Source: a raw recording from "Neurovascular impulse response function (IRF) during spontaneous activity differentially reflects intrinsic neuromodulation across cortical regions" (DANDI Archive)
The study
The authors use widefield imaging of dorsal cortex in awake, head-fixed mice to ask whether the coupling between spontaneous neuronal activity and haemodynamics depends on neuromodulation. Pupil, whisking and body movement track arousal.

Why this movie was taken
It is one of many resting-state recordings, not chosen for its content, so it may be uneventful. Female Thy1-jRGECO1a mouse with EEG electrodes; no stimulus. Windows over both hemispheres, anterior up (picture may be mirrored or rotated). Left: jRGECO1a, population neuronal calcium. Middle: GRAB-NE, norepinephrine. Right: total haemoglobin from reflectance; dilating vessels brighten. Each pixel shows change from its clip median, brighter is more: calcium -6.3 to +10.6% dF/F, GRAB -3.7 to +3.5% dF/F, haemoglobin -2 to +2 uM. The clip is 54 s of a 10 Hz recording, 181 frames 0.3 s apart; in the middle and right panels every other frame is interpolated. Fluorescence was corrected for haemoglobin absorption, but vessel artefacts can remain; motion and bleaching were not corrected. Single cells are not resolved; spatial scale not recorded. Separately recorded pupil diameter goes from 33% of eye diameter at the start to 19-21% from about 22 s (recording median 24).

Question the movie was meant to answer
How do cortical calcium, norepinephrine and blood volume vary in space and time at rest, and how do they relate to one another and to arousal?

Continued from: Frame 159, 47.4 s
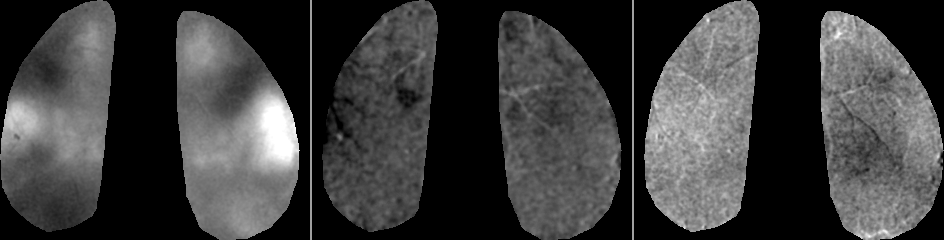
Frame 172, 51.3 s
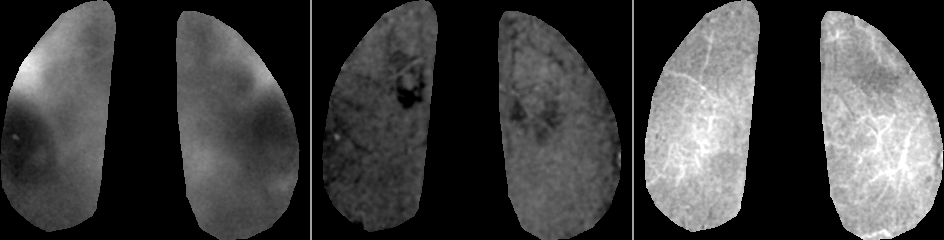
Excitatory neurons complete two lateral burst-and-silence cycles, and blood follows them. The unequal lateral bursts break into small foci by 48.0 s and become bilateral troughs at 48.6 s. Blood rises beside the stronger burst by 48.0 s, then fills branching vessels there and farther back at 48.6 s, probably neurovascular dilation, before draining by 49.2 s.

Lateral neurons fire strongly again in both hemispheres at 49.5 s. Anterolateral neurons then fall silent on both sides while a posterolateral focus in one hemisphere grows from 50.1 s into intense bilateral bursts at 50.7 s, followed by medial activity at 51.0 s. By 51.3 s the pattern has reversed, consistent with recruited inhibition and anterolateral rebound. Vessels behind begin refilling by 50.1-50.4 s, within a second of the 49.5 s burst, so that burst is a plausible trigger; the 50.7-51.0 s activity may add to the blood peak at 51.3 s. Blood stays lower anterolaterally in one hemisphere, where neurons had been quiet.

GRAB-NE rises with lateral blood at 48.0 s and falls as blood drains at 49.2 s, so the inverse relation between the two does not always hold. Clearance or motion may contribute, and the medial dark spots persist at the same sites, consistent with stronger sensor signal there.

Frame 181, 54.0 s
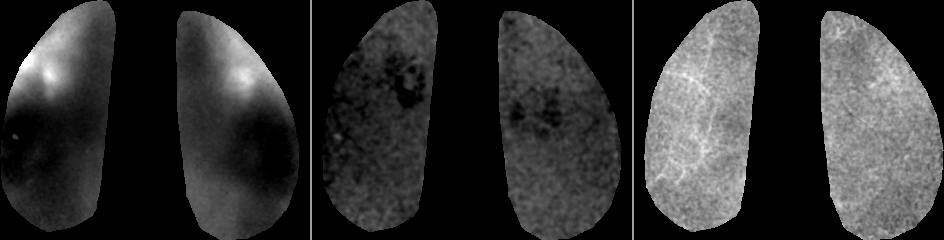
Excitatory neurons fall into the deepest widespread silence of the clip and end with another full handover to anterolateral cortex. The lateral troughs rebound within 0.3 s, with posterolateral foci active on both sides by 51.6 s. At 51.9 s calcium collapses across nearly all of one hemisphere and, less deeply, in the other, to the lowest level either reaches. Activity recovers in lateral and central cortex at 52.2 s, dips again at 52.5 s, and becomes medial and posterior by 53.1 s. So broad and brief a trough suggests withdrawn thalamic or callosal drive, a down state, more than local inhibition. At 53.4 s anterolateral neurons ignite in both hemispheres. One lateral area is already deeply silent, but its counterpart keeps a focus that is gone by 54.0 s, so this silence is staggered, probably through recruited inhibition.

Blood volume peaks near 51.6 s, then drains, most in one hemisphere's anterior and medial cortex, even though neurons there are partly active at 53.1 s. By 54.0 s it has partly evened out, too early to judge any dilation from the final burst.

GRAB-NE falls at first with the draining blood at 52.2 s, rises as blood drains further by 52.8 s, and is low again at 54.0 s. Its medial dark spots fade and return with it, not with the blood at those sites, as expected of sites with a strong sensor signal. With the pupil small and body movement near its median, norepinephrine's own contribution remains unresolved.

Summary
Cortical excitatory neurons fire without a stimulus in brief bursts shared between hemispheres, and vessels respond about a second later on top of larger shared swings. Lateral patches led early (0.0–0.6, 4.8, 7.5 s). One hemisphere's patch fired alone at 14.1 s and had recruited its partner by 14.4 s. Activity then passed repeatedly between lateral and anterolateral cortex, with a very strong anterolateral burst at 25.8 s and silent phases behind the active front (32.4, 45.0 s). Both hemispheres reached their deepest silence at 51.9 s, before a bilateral anterolateral handover at 53.4–54.0 s. Recruited inhibition or withdrawn thalamic drive probably shapes these troughs.

Blood volume combined local dilation (9.9–12.0, 15.0–16.5, 25.8–27.0, 36.6–37.2, 48.0–48.6 s) with swings across both hemispheres (19.8–21.6, 51.3–51.6 s), suggesting shared vascular tone. GRAB-NE fluctuated around a steady high level until about 26 s, then stepped down and kept declining. The pupil narrowed from 33 to about 20% before that step and was nearly flat after it.

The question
The movie answers partly. Calcium varies fastest, in mirrored but sometimes unequal patches: left and right anterolateral areas correlate at about 0.8, lateral areas at 0.5–0.7. Blood volume is slower and broader. Local calcium leads local blood volume by 0.9–1.5 s, but only with correlations near 0.4, and blood is near its lowest at 19.8 s despite anterolateral activity.

GRAB-NE is mostly diffuse and opposes blood volume at almost no lag (detrended correlation about -0.64), as constriction or absorption residue could each predict. The relation is about 0.9% dF/F per uM here and in another recording of this mouse, but shallow (0.2 or less) in a mutant-sensor mouse and at most 0.3 in three other recordings with working sensor. Its steepness is therefore specific to this mouse, and that comparison does not settle the cause. Several steps resist a simple absorption account: GRAB-NE drops 2% at 5.4–6.0 s with blood nearly unchanged, and does not fall when blood jumps 0.9 uM at 14.4–15.0 s. Large vessel branches, which vary together in the GRAB-NE and calcium signals, do look like optical residue or motion.

GRAB-NE and pupil decline over the clip but are uncorrelated within 0–22 s and after 22 s. The late decline is present at matched blood volume, so residue does not explain it; bleaching alone would not readily give a step. In other mice noradrenergic axons lead the pupil by about a second (PMC5105162), so a fall that lags the pupil is not readily tied to arousal. One uneventful clip cannot show that arousal or norepinephrine alters coupling.

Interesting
1. Calcium swings between lateral and anterolateral cortex grow late in the clip, about 40% larger after 38 s than at 22–38 s, although the pupil is equally small in both periods. The two areas are nearly uncorrelated at zero lag, so the alternation is episodic rather than strict. Deepening down states are possible. Low to moderate confidence. Compare burst and trough amplitude with EEG delta power across recordings.

2. Medial GRAB-NE rosettes, bright at 14.1 and 19.8 s and dark at 6.0, 37.2 and 54.0 s, occupy fixed sites that recur in another recording of this mouse. They exaggerate the surrounding GRAB-NE change by roughly 40–55% and do not match local blood volume. Strong sensor expression is the likeliest reading. Absorption should dim all fluorescence by the same fraction, so this extra gain favours a real sensor component in the swings, without proving it. High confidence in the fixed sites, moderate in the cause. Test with histology and a mutant sensor expressed in the same pattern.

3. One hemisphere's central vessels dilate conspicuously at 37.2 s although both central patches were active, and nearby straighter vessels darken from 37.5 s. Neurovascular gain may differ between sites, and arterioles and veins may change differently. Moderate confidence in the asymmetry, low in vessel identity. Test with two-photon diameter and flow imaging and repeated bilateral stimulation.

